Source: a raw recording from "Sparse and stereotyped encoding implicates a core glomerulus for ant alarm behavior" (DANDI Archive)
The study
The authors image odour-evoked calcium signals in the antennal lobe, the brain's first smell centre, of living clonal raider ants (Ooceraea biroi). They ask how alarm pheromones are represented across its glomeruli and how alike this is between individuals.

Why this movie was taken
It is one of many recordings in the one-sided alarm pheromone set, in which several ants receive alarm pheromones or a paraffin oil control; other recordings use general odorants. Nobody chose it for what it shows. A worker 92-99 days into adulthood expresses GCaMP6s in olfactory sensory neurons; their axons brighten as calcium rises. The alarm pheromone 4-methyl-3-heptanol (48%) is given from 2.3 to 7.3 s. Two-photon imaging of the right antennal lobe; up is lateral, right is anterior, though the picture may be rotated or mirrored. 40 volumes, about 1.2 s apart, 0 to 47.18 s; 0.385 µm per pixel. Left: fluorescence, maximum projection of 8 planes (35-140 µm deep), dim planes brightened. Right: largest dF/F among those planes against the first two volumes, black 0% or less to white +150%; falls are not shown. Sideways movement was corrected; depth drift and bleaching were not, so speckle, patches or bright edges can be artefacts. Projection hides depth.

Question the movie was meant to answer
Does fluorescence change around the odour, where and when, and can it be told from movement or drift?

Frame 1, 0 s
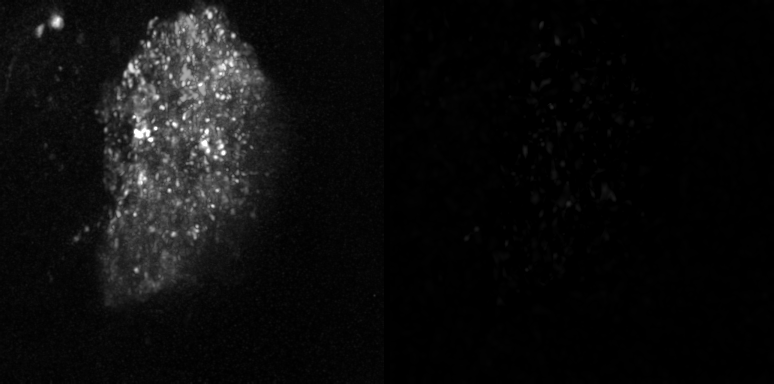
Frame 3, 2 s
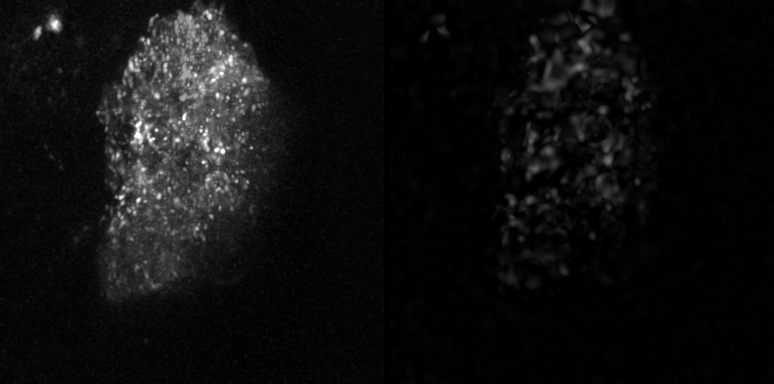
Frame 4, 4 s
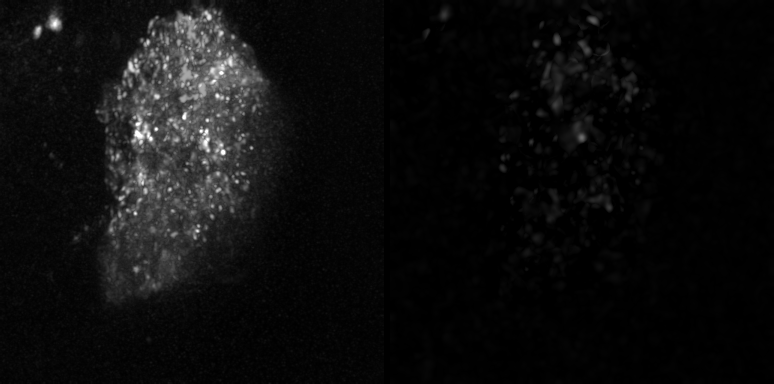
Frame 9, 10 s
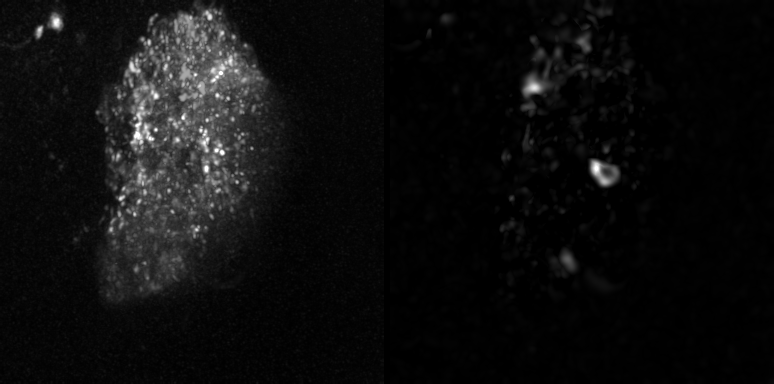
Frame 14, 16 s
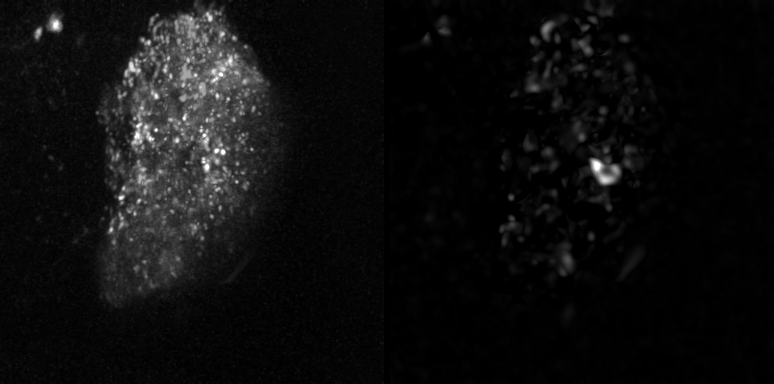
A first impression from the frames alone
Very sparse rise in one or two glomeruli, starting after the nominal odour window. Seen: at frames 8-9 a compact anterior ring and a weaker medial site brighten while nearly all of the lobe stays dark. Brain movement looks small in these volumes, so displacement explains it poorly. Earlier notes report the same places in this ant's two other alarm-odour recordings. Known: neurons sharing a receptor generally converge on one glomerulus. Inference: among about 500 glomeruli, one or two are recruited, and most of the late onset is delivery delay. A strong, high-concentration odour giving so few sites is worth a second look.

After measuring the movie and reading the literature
Alarm scent lights up few brain spots, late
When one ant smelled a strong alarm scent, one tiny spot in its first smell centre clearly lit up and a second probably did, a few seconds after the valve command, which fits the sparse code its makers published and the delay their analysis already allows for.

Two refuting tests could not be run: no paraffin oil or air trial was offered, and the planes are already merged. What follows is therefore about when and where light rises, and the cause is inferred.

In this ant, one ring about 11 µm across in the anterior antennal lobe brightens by about 64% after the alarm odour, and a weaker medial site by about 31%. The ring is secure: an outline drawn in a repeat trial finds it here, with none of 1,500 other placements as strong, and it recurs in 2 of 2 other recordings of the ant. The medial site is only probable (cross-trial p 0.036 and 0.094). A third, posterior-lateral spot recurs too, but flickers and is early in the repeat trial, so it may be movement.

Some of the pattern follows the odour. Two sites seen with 4-methyl-3-hexanol are absent from both 4-methyl-3-heptanol trials. The ring itself, however, appears in all three, so a response to the vehicle or air puff is not excluded by these movies. The follow-up paper reports a constant baseline with paraffin oil, in other ants.

The lateness is shared. Ring and medial site reach 20% of their rise at 8.2 s; the clear sites in 4 of 5 other movies do so at 6.3-7.7 s. The remaining movie, rec_16005069, has one borderline late site and three areas already up during the odour, which counts against a uniform rule. The same laboratory's methods take frames 1-5 as baseline, because responses are typically not yet detected, and frames 9-14 as peak. Tubing, vapour, sampling, indicator and neurons were not separated.

Could the picture itself make this? Not the ring's presence: the plain fluorescence rises 30% at the same place. The sparseness, yes in part. Only 8 of 33 planes are used, dim pixels are damped, falls are hidden, and a maximum projection can merge stacked sites. The baseline is two volumes. Widespread late speckle is drift. 'A few' is safe; 'one or two of 500' is not.

Sparse alarm coding is the source study's title, and this ant is in its list. I could not read that paper. The nearest paper I opened, PMC11265976, reports sparse responses to this odour and dose and names two glomeruli already known from 90-day-old ants. The ring may be one of them; that was not tested. Nothing is left as new except an untested one-ant difference in onset between two alcohols. The claim covers one ant, three trials.

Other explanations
(1) Movement or depth drift. Ring: against, by small shift, smooth trace, raw brightening, repeats; probability 0.04. A depth shift triggered by the odour could repeat in place and was not excluded by single-plane or 3-D registration. Medial site 0.2; posterior-lateral spot about 0.5, because it is jagged, early in the repeat trial and up again at the end. (2) Air puff or vehicle. Partly against: hexanol-only sites. But the ring itself rises with all three trials of this ant, so the shared site is exactly what a vehicle or puff response would look like, and hexanol-only sites do not clear it. Indirect against: the follow-up paper says ants first received paraffin oil and kept a constant baseline, a different cohort. Probability 0.05 for the ring. (3) Off-response or slow neurons. Against: late onset in several ants and two odours, authors' frame windows. For: half-rise of the ring is 7.0 s with hexanol against 8.7-9.0 s with heptanol. Probability 0.04. (4) Sparseness made by display: see full report; it limits the count, not the presence of the ring.

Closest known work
Nearest opened: PMC11265976. Same: species, indicator, 4-methyl-3-heptanol at 48%, sparse response at all ages, only a small fraction of about 500 glomeruli responding, two or fewer typically in a plane, six focal glomeruli named (PGb, PGa, G1-G4), baseline frames 1-5 and peak frames 9-14. Captions of Figs 2C and 3A suggest comparable maps and planes. Differs: 2-week and 2-month ants; no 4-methyl-3-hexanol result in the passages read. Left as new: nothing established. PMC2841603 (passages opened): Camponotus fellah, general aliphatic odours, about 46 visible surface glomeruli; no whole-lobe alarm map in the passages read. PMC9941220 (abstract only): chemistry and behaviour. PMC13733831 (short text only, no match).

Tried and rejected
Sideways movement as cause of the ring (rejected). Post-hoc choice of the region (re-tested with outlines from other trials; ring survives, medial site is borderline). Chance map overlap (map correlation 0.73 with the repeat and 0.44 with hexanol, against shifted-map maxima 0.29 and 0.16; part of this comes from the doubtful lateral spot). Stereotypy across ants: unregistered maps correlate between -0.04 and 0.01 with this ant's, so not testable here. 'All movies start late': narrowed, because the repeat trial has a site at (133,213) and rec_16005069 three sites already up during the odour (frames 4-7); these are jagged or unsettled and may be movement. 'Every movie shows a clear sparse rise': withdrawn, rec_16005069 does not.

